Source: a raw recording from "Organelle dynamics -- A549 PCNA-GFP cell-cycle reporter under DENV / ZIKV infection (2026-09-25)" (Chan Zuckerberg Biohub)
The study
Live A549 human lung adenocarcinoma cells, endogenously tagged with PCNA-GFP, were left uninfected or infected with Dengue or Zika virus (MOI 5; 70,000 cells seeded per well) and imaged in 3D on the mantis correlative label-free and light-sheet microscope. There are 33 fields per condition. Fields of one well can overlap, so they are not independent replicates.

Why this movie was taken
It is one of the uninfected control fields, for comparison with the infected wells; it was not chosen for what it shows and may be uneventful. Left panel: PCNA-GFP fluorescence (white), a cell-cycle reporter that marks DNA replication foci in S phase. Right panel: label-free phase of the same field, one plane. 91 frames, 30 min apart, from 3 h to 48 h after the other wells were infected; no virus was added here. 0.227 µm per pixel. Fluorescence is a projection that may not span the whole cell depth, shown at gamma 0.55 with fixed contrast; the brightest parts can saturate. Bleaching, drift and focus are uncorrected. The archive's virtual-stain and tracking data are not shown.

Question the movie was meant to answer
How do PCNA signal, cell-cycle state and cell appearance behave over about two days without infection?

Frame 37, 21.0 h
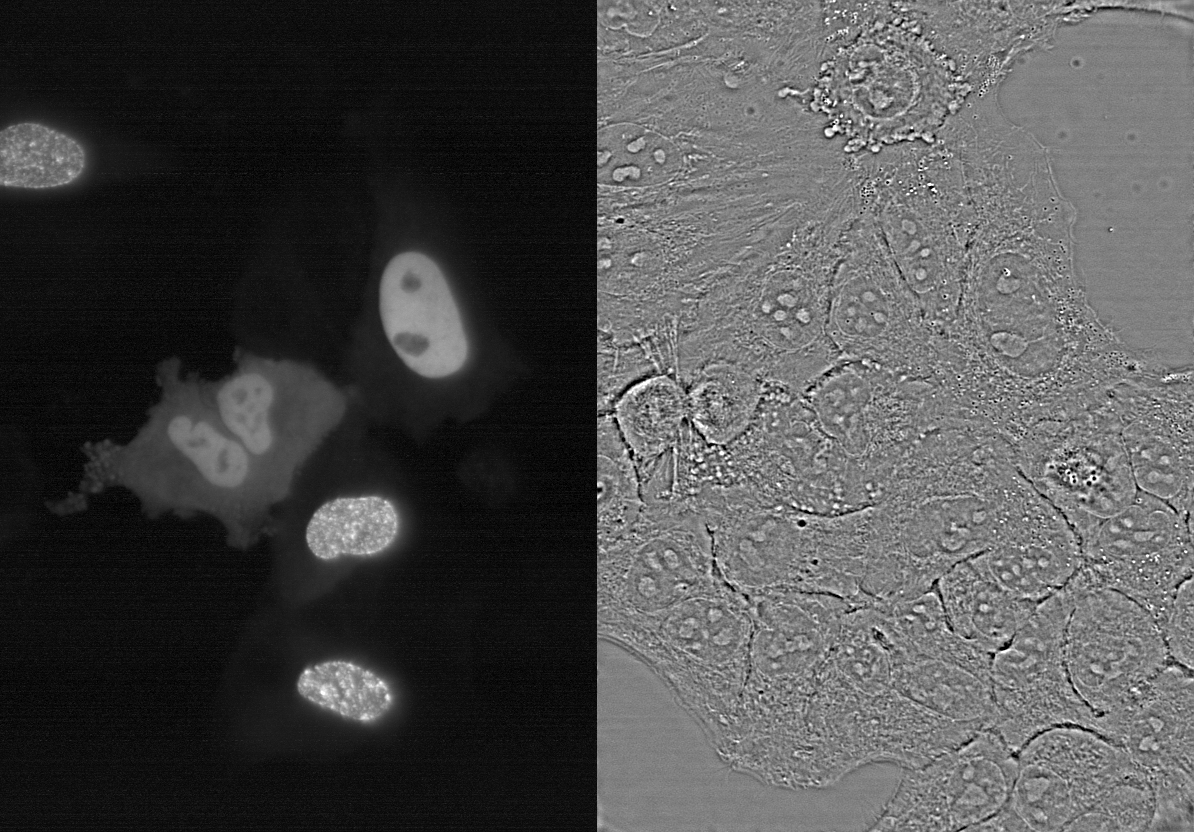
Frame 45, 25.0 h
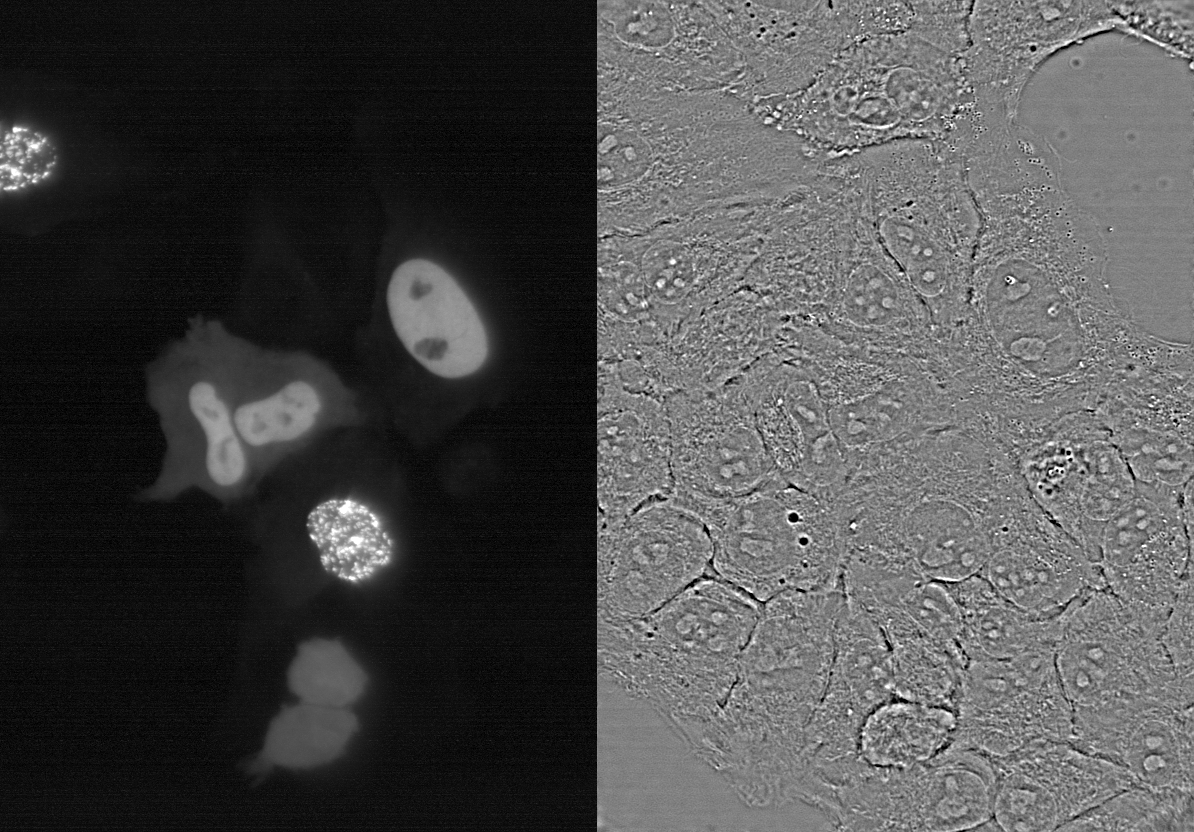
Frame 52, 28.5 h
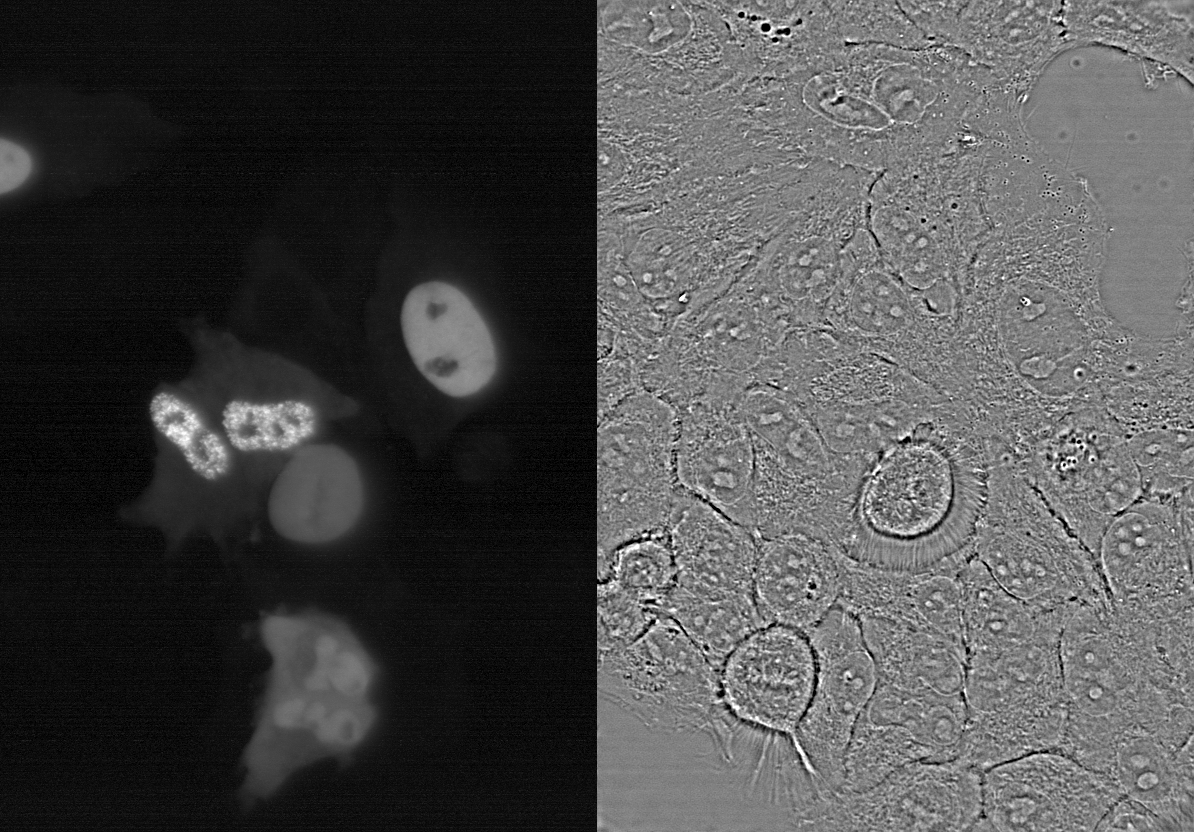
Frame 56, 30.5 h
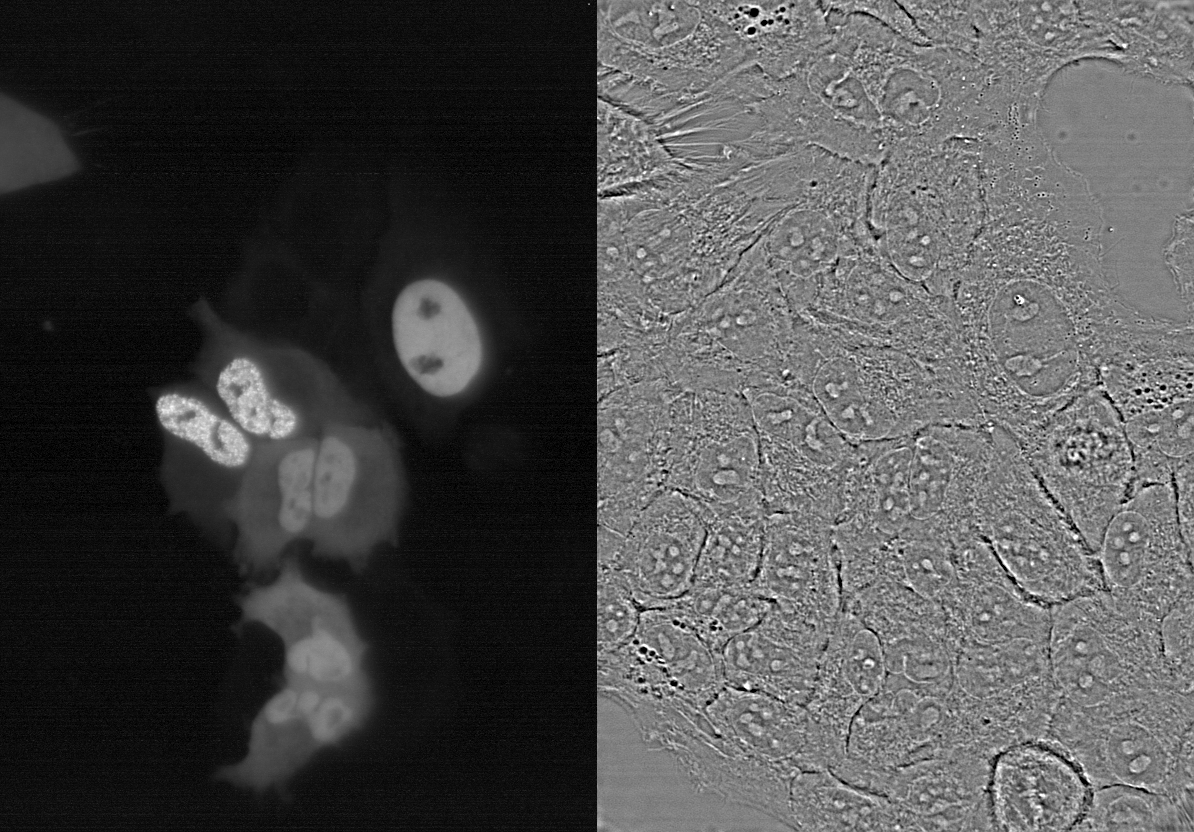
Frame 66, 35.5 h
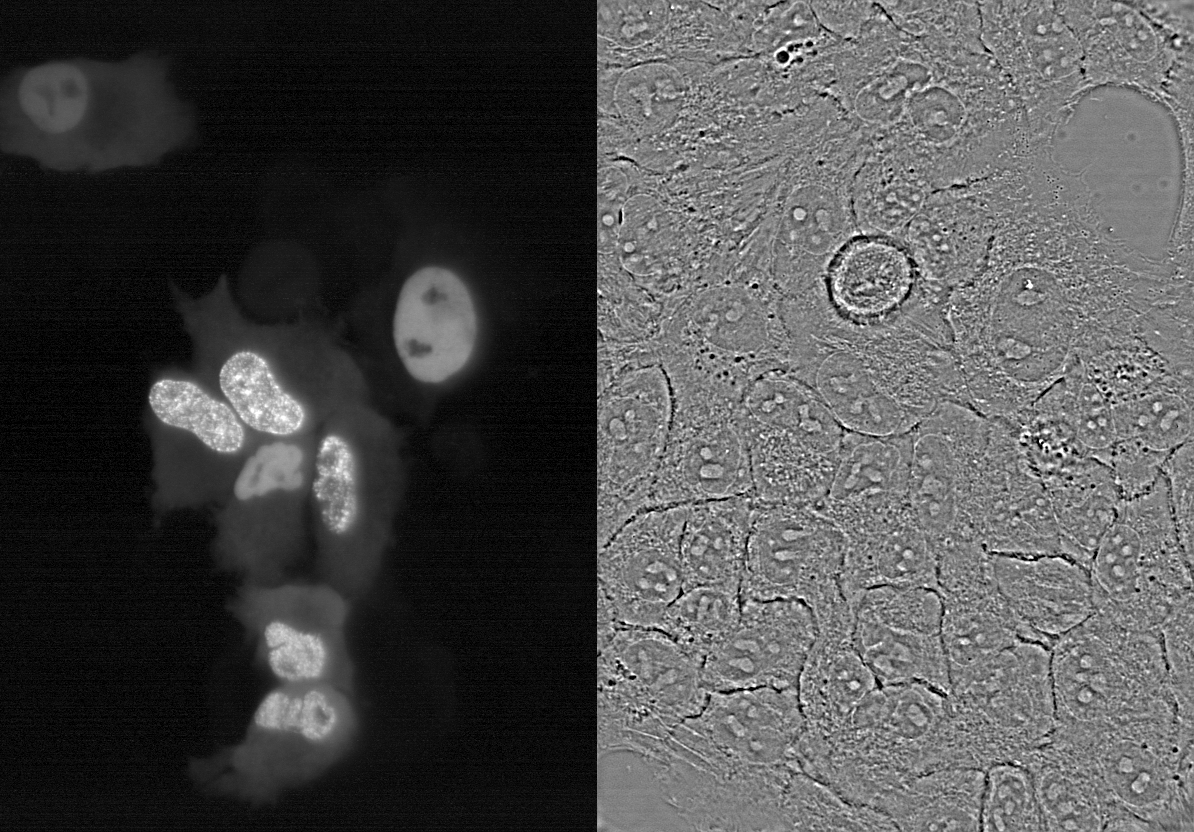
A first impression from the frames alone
Post-mitotic nuclear return of PCNA gets slower from early to late divisions, and almost fails in the last generation. Frames: after the upper-left mitosis (7.5-8.0 h) PCNA is concentrated in a nucleus by 8.5-9.0 h. After the central division (19.5 h) the nuclei refill, but the cytoplasm stays clearly bright for hours. The lowest pair (25.0 h), the middle pair (29 h) and the second upper-left daughter (31 h) keep strong cytoplasmic PCNA for many hours. The four central granddaughters (44-45 h) are nearly even at 46.5-48.0 h, and at least one nuclear area looks no brighter or slightly dimmer than its cytoplasm, although phase shows nuclei with nucleoli. Established knowledge: a GFP-tagged PCNA trimer is too large to equilibrate quickly through intact pores, so an even distribution means weak import, strong export or a leaky envelope. Inference: the defect may build up with time, light dose or number of imaged divisions. The trend is not strictly monotonic, and another control field noted earlier holds a late division with fast return, so cell-specific damage or lineage may matter more than clock time.

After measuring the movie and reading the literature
Later-born cells regain nuclear PCNA less
In 24 divisions of uninfected cells, the replication protein PCNA was less concentrated in the new nuclei 1.5 hours after later divisions than after earlier ones, and in 3 of the 24 the nuclei were dimmer than the surrounding cytoplasm.

What is missing first: there is no unexposed control, 3D ratio or second import reporter, and all fields come from one well. The pattern is seen; its cause is untested.

PCNA fills the cell when the nuclear envelope opens at mitosis and then returns to the daughter nuclei. The first reader saw this return weaken through the movie. It does. At 1.5 h after separation the nucleus/cytoplasm ratio in the main field falls from far above 5 (8 h; inexact) through 2.9, 1.4, 2.9 and 1.7 to 0.86 and 0.94 at 44-45 h (n=7, rho -0.86). In the 44 h division, phase shows nuclei with nucleoli where PCNA is no brighter than the cytoplasm.

Over 24 divisions in five control fields the ratio falls with time (rho -0.64, p=0.0008). It survives dropping the two highest or the three lowest divisions and shifting disks by 5 pixels. No other single field is significant alone. Only 3 of 24 divisions fall below 1, and one of these, 0.94, is practically even.

The clock is not the whole story. In field 0002 a bright pair is diffuse in the very first frame and slow for hours, before much light was delivered. It then forms replication foci and divides at 26 h, and the two daughters measured read 0.78. Accumulated imaging light cannot easily explain this one family, though it could still drive the general drift.

I first read this as a limit set by PCNA load, because brighter mothers gave lower ratios (rho -0.53, p=0.007). Re-checking weakened it. The brightness for the 0002 division had been read on the sister of the true mother. Without it, the effect adjusted for time is -0.28, p=0.20; field 0105 shows none (0.0, n=7); and the third brightest division, E1, reads 2.16. Load remains a possibility, not a result.

The projection could create part of the drift. Early high-ratio cells are large and flat, later ones smaller (some areas unreliable), and cytoplasm above and below a nucleus pulls the ratio towards 1. It does not easily make a nucleus dimmer than its cytoplasm, as in M6 and F3, which kept ratios below 1 in all 200 shifted measurements.

The closest paper opened, PMC5464964, reports low nuclear endogenous PCNA for 8-10 h after mitosis, so slow filling itself is expected. The decline in later-born cells and the rare nuclei dimmer than cytoplasm are what I did not find in print, after a limited word search.

A decisive test is the 3D ratio in low-light and normal-light arms at matched density, with an NLS reporter and sorted dim and bright clones.

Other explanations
1. Cumulative light or imaging damage (about 20%). For: the time effect remains after adjusting for brightness (-0.55, p=0.006 over 24; -0.58, p=0.004 without F3). Against: the field 0002 pair is diffuse at frame 1, and affected cells later replicate and divide. This excludes it only for that family; it stays possible for the general drift, because time and light dose cannot be separated here.

2. Projection of thicker late cells, a measurement effect (about 20% as the whole drift). For: early high-ratio cells are large (mitotic area 965 um2 M1, cut by the edge; 772 H2) against about 250-400 for many later ones, with some areas unreliable. Against: dilution moves a ratio towards 1 and does not easily give 0.73-0.93, although uneven cell height could lower M7's 0.94.

3. High reporter load limits nuclear return (about 10% as main cause). Evidence as above; not independent of time.

4. Envelope rupture or misassembly (about 5%). For: lobed nuclei in M3 and the central lineage. Against: lobed nuclei in M2, H5 and E1 read above 2.

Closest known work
PMC5464964 (opened at selected passages), endogenous mRuby-PCNA in several lines. Same: PCNA spreads through the cell at envelope breakdown, and nuclear PCNA stays low for 8-10 h after mitosis, then rises about 2-fold. Differs: the passages read report no decline with time in culture and no nuclei dimmer than cytoplasm. What is left as new is only those two points.
PMC10620154 (not opened, abstract): light causes mitotic defects in live imaging; nuclear return of PCNA is not mentioned.
PMC11160728 (not opened, abstract): cohesin forms re-enter nuclei at different speeds after mitosis; a difference between proteins.
PMC13761373 (not opened): nuclear blebs and rupture after mitosis; a lead for rival 4.

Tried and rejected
First draft headline that the brightest cells refill slowest: withdrawn after F3's brightness was found to come from its sister cell and the adjusted effect fell to p=0.20. First measurement had misplaced disks (H4, H5, G1, one F1 daughter) and gave rho -0.33, p=0.11 with time; corrected after overlays. M1's cytoplasm disk was moved off nuclear glow. Integrated mitotic intensity dropped because segmentation merged neighbours (M7, E5). Not scored: E6, E7, E8, H8, the lowest pair's last divisions and the lower F3 sister's daughters, so the set is not exhaustive. The field 0002 reading at frame 80 (0.32/0.23) is one cell whose identity was not tracked. Marking was unblinded; p values are descriptive.

